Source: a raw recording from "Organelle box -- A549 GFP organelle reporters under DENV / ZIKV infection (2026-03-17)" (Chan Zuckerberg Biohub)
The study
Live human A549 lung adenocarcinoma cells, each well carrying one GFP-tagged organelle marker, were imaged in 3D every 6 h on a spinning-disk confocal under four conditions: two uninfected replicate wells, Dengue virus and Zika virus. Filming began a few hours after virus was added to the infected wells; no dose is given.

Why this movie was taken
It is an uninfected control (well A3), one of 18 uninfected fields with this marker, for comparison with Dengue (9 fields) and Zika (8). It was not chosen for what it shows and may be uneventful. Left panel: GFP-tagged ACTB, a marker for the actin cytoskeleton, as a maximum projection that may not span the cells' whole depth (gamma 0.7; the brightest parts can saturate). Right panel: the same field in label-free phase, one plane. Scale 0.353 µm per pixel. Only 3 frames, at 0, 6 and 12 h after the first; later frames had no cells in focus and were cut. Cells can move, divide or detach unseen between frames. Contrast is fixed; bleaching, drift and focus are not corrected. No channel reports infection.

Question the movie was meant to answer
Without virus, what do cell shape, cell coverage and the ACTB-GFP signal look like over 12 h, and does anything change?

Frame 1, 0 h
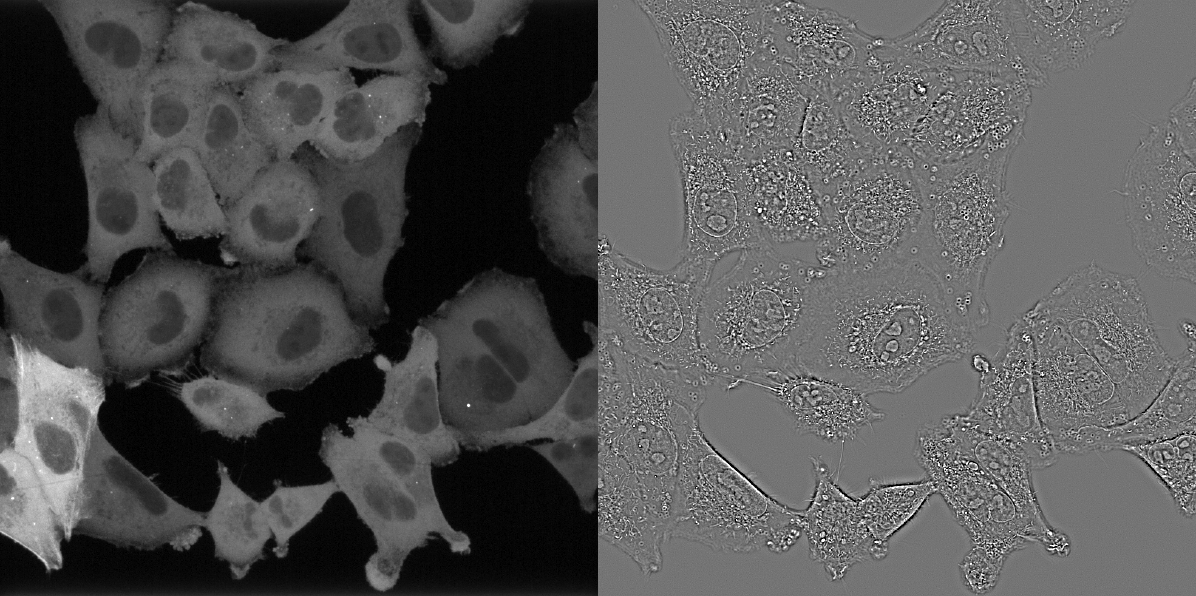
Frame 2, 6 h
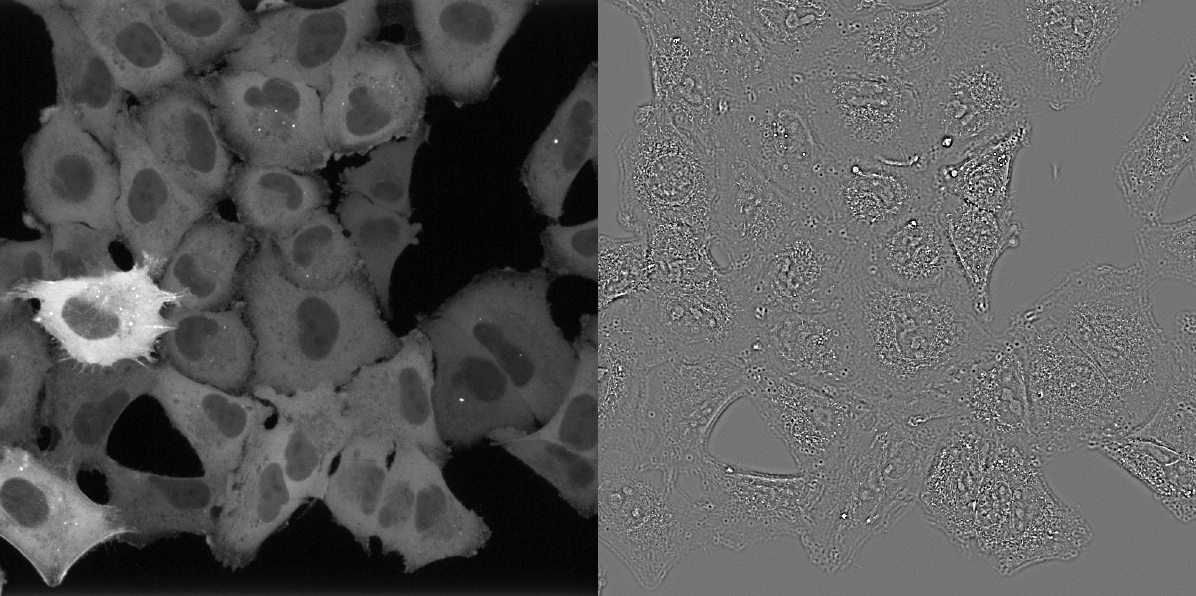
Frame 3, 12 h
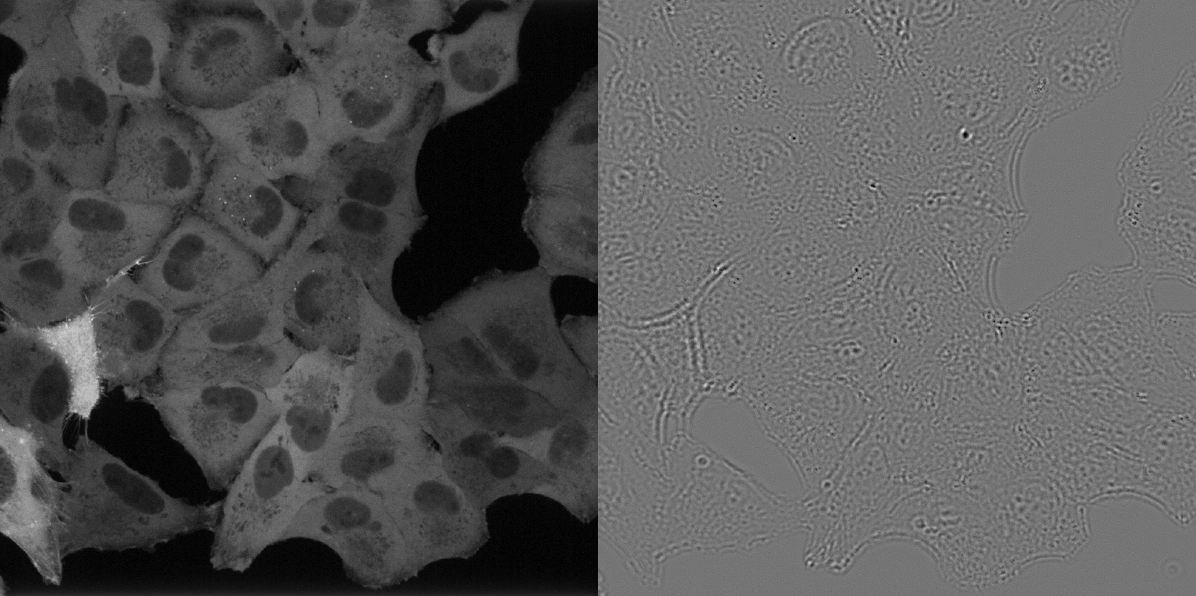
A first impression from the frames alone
Brightest cell is replaced by a stippled, nucleus-free wedge. Seen: at 6 h one very bright, spiky cell has a clear nucleus. At 12 h its probable place holds a wedge with about a third of the footprint, roughly a quarter to a third of the total ACTB-GFP and no nuclear shadow. Its surface is densely stippled and fine strands leave both ends. Inference: in a maximum projection a dim neighbour cannot hide a brighter cell lying within the same slab. The missing signal must therefore be outside the projected depth, have moved away, or be lost. Options are a cell squeezed up or down by closing neighbours with only its microvillus-like surface in the slab, an anucleate fragment left by a departing cell, or a different cell. Its neighbours look intact around it, so this could be an early extrusion-like or pinching event in an uninfected control, which would matter as a baseline for virus-induced cell loss.

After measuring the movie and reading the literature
Brightest uninfected cell gives way to nucleus-free wedge
In one uninfected field, a wedge a third the size and with no visible nucleus stands at 12 hours near where the brightest actin-GFP cell was at 6 hours; it is probably the same cell drawn in, but a flat projection and a focus failure mean loss of cell material cannot be judged.

What cannot be tested comes first. The 12 h z-stack, a nuclear or death dye and frames between 6 and 12 h are not available, so the wedge's identity, height and fate are inferred from one event.

At 6 h the brightest ACTB-GFP cell is spread and spiky, with a large nuclear shadow. At 12 h a concave wedge lies 19 µm away with 31% of the footprint (395 against 1,260 µm²), 28% of the projected GFP and no nuclear shadow. Fibres cross a gap at its lower end; a strand lies off the other, and 57% of the strand and 47% of the wedge fall within the old footprint. The observation stands, except that the stipple is not stronger than in other bright cells (3.3% against 4.2-6.2%).

The inference that signal is 'missing' is weak. A maximum projection keeps only the brightest voxel along each line, so its total follows footprint, and the wedge is about as bright per pixel as the cell was, relative to its field. In the one measurable control a bright cell in Dengue field 4 rounds for division, falls to about 36% of its estimated projected GFP, and the cluster later has more signal than before.

The control has a limit: that cell is mitotic. Of 20 bright object-frames in six movies, 17 show nuclei; the three that do not are two mitotic cells and the wedge. No non-mitotic bright cell, even a compact one, lost its nuclear shadow elsewhere. Something further is needed, and a displaced projection slab is the obvious candidate. Frame 3's phase contrast is the lowest of 28 frames (SD 10.9; others 23.4 or more) and its fine GFP texture is the highest, but GFP nuclear contrast, mid-band texture and puncta are ordinary. The projection could thus have produced the lost total, and perhaps the missing nucleus; neither is proved. A search for out-of-slab haze found nothing distinctive.

I favour one intact, retracted, probably taller cell (about 60%). Early extrusion (12%) differs only in fate. A different bright cell (12%) would need moves of 56-69 µm. Mitosis (7%) lacks a plate and a convex outline. A fragment (6%) has only the missing nucleus in its favour.

The nearest paper opened, PMC10165398, shows interphase HeLa cells drawing in and leaving retraction fibres, with height measured separately from projected area. PMC12571905 shows brief shrinkage before extrusion in crowded MDCK. What is left as new is one unresolved example. The record has no paper. The practical lesson is technical: in this frame, projected ACTB-GFP and an absent nuclear shadow should not be scored as cell loss.

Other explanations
1. Early extrusion or de-adhesion (about 12%). For: shrunken, fibres, neighbours closing. Against: a free gap remains beside it; coverage is 81%; no later frame or death marker. Differs from the best explanation only in the cell's fate.
2. A different bright cell or daughter from the left-edge group (about 12%). For: a move of about 48 µm seems to occur from 0 to 6 h (by eye). Against: swapping needs 56-69 µm, against 19 µm.
3. Mitotic or just-divided (about 7%). For: the only 2 other nucleus-free bright cells are mitotic; similar area (395 against 335-356 µm²). Against: concave outline, no plate-like slit, which mitotic cells show even when polygonal; bright daughter-like cells show nuclei.
4. Anucleate fragment (about 6%). For: 17 of 17 other non-mitotic bright object-frames have nuclei, so absence may be literal. Against: 395 µm² is large; no equally bright nucleated body seen leaving, though the frame edge is near.
5. Other, including bleaching or saturation (about 3%).
Across several of these: cell body outside the slab. Halo around the wedge (9.4, 6.9, 4.6% of its median at 3-6, 6-10, 10-15 px) lies within the range of other bright cells (up to 23, 14, 11%), so there is no distinctive out-of-slab haze; the left neighbour's nucleus stays dark (49; others 45-130). This does not exclude a body further from the slab or under the wedge itself.

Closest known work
Nearest: PMC10165398 (opened): interphase HeLa cells losing adhesion round up, leave retraction fibres, and are scored for area on maximal projections and for height separately on orthogonal views. Same: a cell draws in and leaves fibres. Differs: enzyme- or drug-driven, minutes, round cells, z measured. Left as new: only one unresolved, unperturbed A549 example.
PMC12571905 (opened): crowded MDCK cells shrink for minutes before live extrusion. Differs: dense monolayer, fate seen.
PMC10104879 (opened in part): mitotic rounding and retraction fibres; matches the mitotic controls, not the wedge.
PMC4696517 (abstract only): mitotic MDCK cells pushed out of confinement.
PMC7349681 (abstract only): review of epithelial extrusion.

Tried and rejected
Drift (2.3 px or less between frames 2 and 3). Bleaching and saturation. Special stippled surface (texture not higher than other bright cells). Out-of-slab haze as a sign of a hidden body: tested, not distinctive. Metaphase: no plate slit or convex outline. Slab shift from GFP: mixed, so not established. The dark-blob detector misses nuclei in edge-cut masks and in objects with median below about 470, so those were left out of the count.

